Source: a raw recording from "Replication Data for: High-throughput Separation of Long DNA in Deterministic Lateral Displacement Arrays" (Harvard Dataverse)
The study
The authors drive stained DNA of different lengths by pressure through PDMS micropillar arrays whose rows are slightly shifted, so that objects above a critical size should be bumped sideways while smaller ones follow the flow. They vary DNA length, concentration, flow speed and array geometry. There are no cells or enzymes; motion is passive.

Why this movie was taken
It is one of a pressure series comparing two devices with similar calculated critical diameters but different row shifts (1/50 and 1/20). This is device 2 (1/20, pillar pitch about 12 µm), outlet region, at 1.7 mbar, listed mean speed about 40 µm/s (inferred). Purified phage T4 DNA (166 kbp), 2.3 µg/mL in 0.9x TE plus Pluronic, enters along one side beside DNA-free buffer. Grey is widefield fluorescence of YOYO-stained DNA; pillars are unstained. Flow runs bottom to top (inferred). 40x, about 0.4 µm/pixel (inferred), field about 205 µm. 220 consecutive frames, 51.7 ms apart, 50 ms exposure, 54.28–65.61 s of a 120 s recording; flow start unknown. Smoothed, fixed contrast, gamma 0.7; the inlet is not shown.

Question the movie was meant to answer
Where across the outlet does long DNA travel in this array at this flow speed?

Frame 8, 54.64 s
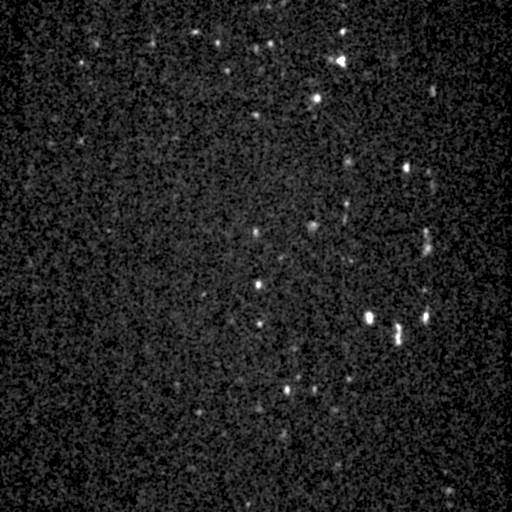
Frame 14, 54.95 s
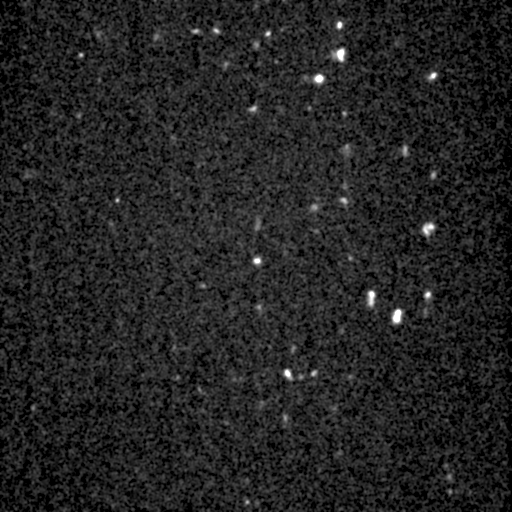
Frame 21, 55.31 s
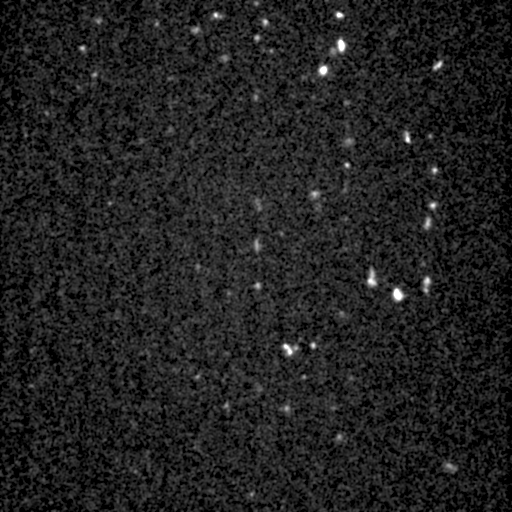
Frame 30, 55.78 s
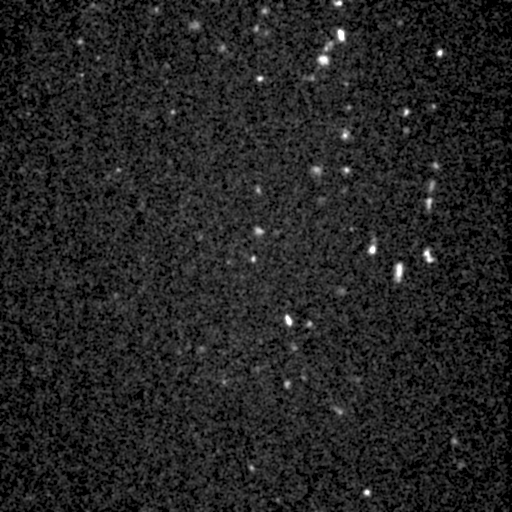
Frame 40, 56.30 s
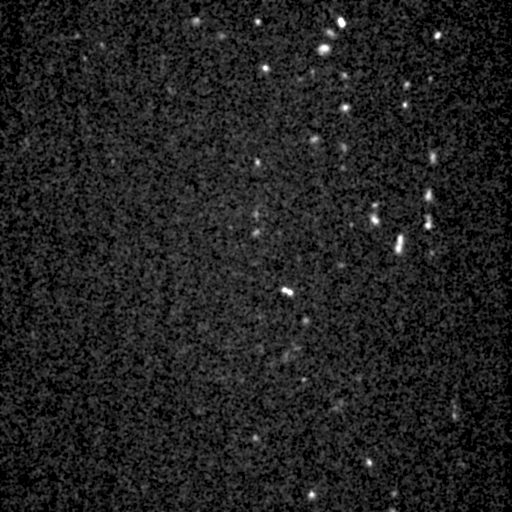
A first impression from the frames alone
DNA parks in slack space behind pillars, returns to the stream, and at least once leaves into the next lane. Seen: several objects stay between rows for one to several seconds while neighbours pass. One fairly bright molecule rejoins its lane by 59.04 s, and by 60.49 s a faint one has left on the opposite side from where it entered. Later, a diffuse object drifts sideways about as far as it moves along the flow. Inference: these low-speed pockets may be where slow DNA changes lanes, by diffusion or weak crossflow, a route that ordinary bump-or-follow sorting does not include.

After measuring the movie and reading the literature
DNA pauses between pillars, rarely leaves opposite side
In a very slow flow through an array of tiny pillars, some DNA molecules slip into the quiet gaps behind pillars for about one to six seconds; nearly all whose entry and exit were seen returned to their own lane, and one clearly left into the neighbouring lane.

Nearly all parked DNA goes back where it came from. In this slow recording most T4 molecules run in straight lanes between pillar columns at about 20 um/s, but some leave the lane and sit between two consecutive pillars of a column, visible as unbroken lines in row kymographs. A census found 63 visits of at least 0.7 s. Of 44 with both sides classified, 42 returned to their own lane and 2 left on the other side, only one of these well resolved.

The return is shown by a bright molecule that spends about 2.5 s in a pocket and rejoins lane x=315 by frame 78. The resolved crossing enters from lane x=344, stays 4.5 s and leaves into lane x=369, with no gaps, jumps or brightness change. A second long stay ends in lane x=315, but its entry precedes the excerpt. The other crossing, at y=200, is faint and could be two objects. The reader's diffuse sideways object was not identified.

The reader suggested that these pockets are where slow DNA changes lanes. One event shows that it can happen; the cause is untested. The crosser's 9.3 um transit is several times what free diffusion would usually give, but it was the extreme of 63 visits, and returners move with similar persistence. The step is also not outside ordinary sorting: fluid passing between consecutive pillars into the next lane is the zigzag step of this method (established knowledge).

The pillar shift ends inside the field, above y=394, in all four device-2 movies opened. The resolved crossing happened in the first pocket row after it. A flow model gives a few per cent of lane flux crossing there, but in the opposite direction. Occupancy is high at that row, yet mainly through a few long stays, and another row well inside the tilted part is as busy. One unfinished visit near the outlet goes the other way. A special role for the seam is therefore not established. The dark spot nearby is probably on the camera or optics.

Single visits cannot be resolved at 100-500 mbar, so repetition is untested. The excerpt cuts off many visits; projection did not create them. The source passages read report summed outlet profiles. The closest opened work treats lateral flow lanes and diffusion in such arrays. What remains new is a timed view of single long DNA molecules in these pockets, with one clear lane change.

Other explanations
(1) Diffusion alone in nearly dead pockets, about 25%: fits the dominance of returns and the mixed directions; strained by the 9.3 um one-way transit.
(2) Outlet or inlet pressure imbalance at 1.7 mbar giving left-to-right crossflow: could explain the direction; untested.
(3) Object swap: <5% for the resolved crossing (no gaps, steady brightness); quite possible for the y=200 event.
(4) DNA passing at another depth over pillars: <5%; it stays in the inter-pillar band and exits into a lane.
(5) Transient sticking to PDMS, about 5% for some visits: most positions drift rather than stay fixed.
(6) Debris deflecting flow, <3%: the dark spot is at the same camera pixel within 4 px in four movies, so probably camera or optics dirt.
Projection or processing: the maximum projection only located candidates; events were followed in consecutive frames. Time smoothing (2 frames) cannot create a 4.5 s track. Excerpting does hide entries and exits (most of the 19 unclassified visits are cut off or lost) and biases counts.

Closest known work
Nearest opened: PMC6110767 (passages): flow lanes and lateral flow into gaps measured by PIV and simulated in sieve-based displacement devices; particles below the critical size follow those lanes. Same transport idea; differs in scale, no DNA, no residence times.
PMC12177873 (opened, passages): theory of advection and diffusion in aligned and slanted pillar arrays; diffusion smooths the size transition. No single-molecule events.
PMC9611613 (opened): source; ensemble profiles in the same device.
Kulrattanarak 2011 (mixed motion), Vernekar 2017 (anisotropic permeability), Kim 2017 (broken flow symmetry): seen only as references in PMC6110767, not opened.
PMC10893274, PMC10603618: search results only; concentrated-DNA waves, another regime.
Left as new: direct timing of single long DNA molecules in the pockets, with one resolved lane change.

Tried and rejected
Seam hot spot: pocket/lane occupancy is 0.89 (y=378) and 0.68 (y=349) against 0.18-0.44 in ten of the other rows, but y=469, inside the tilted part, has 0.82. Visit counts are 8, 7 and 8, with 7 also at y=439. Dropping the two busiest pockets lowers 0.89 to 0.50 and 0.68 to 0.37, with 0.60 at y=469. So the seam excess is mostly a few long stays and is not established.
Common left-to-right direction: one unfinished visit at row 111 goes right to left, and the Stokes model gives the opposite sign at this row with or without outlet dividers.
Debris cause rejected. A single uniform lattice fit hid the shift change; row-by-row measurement fixed it. Nearest-neighbour tracking fragmented dim objects. Eight literature searches found no direct match.

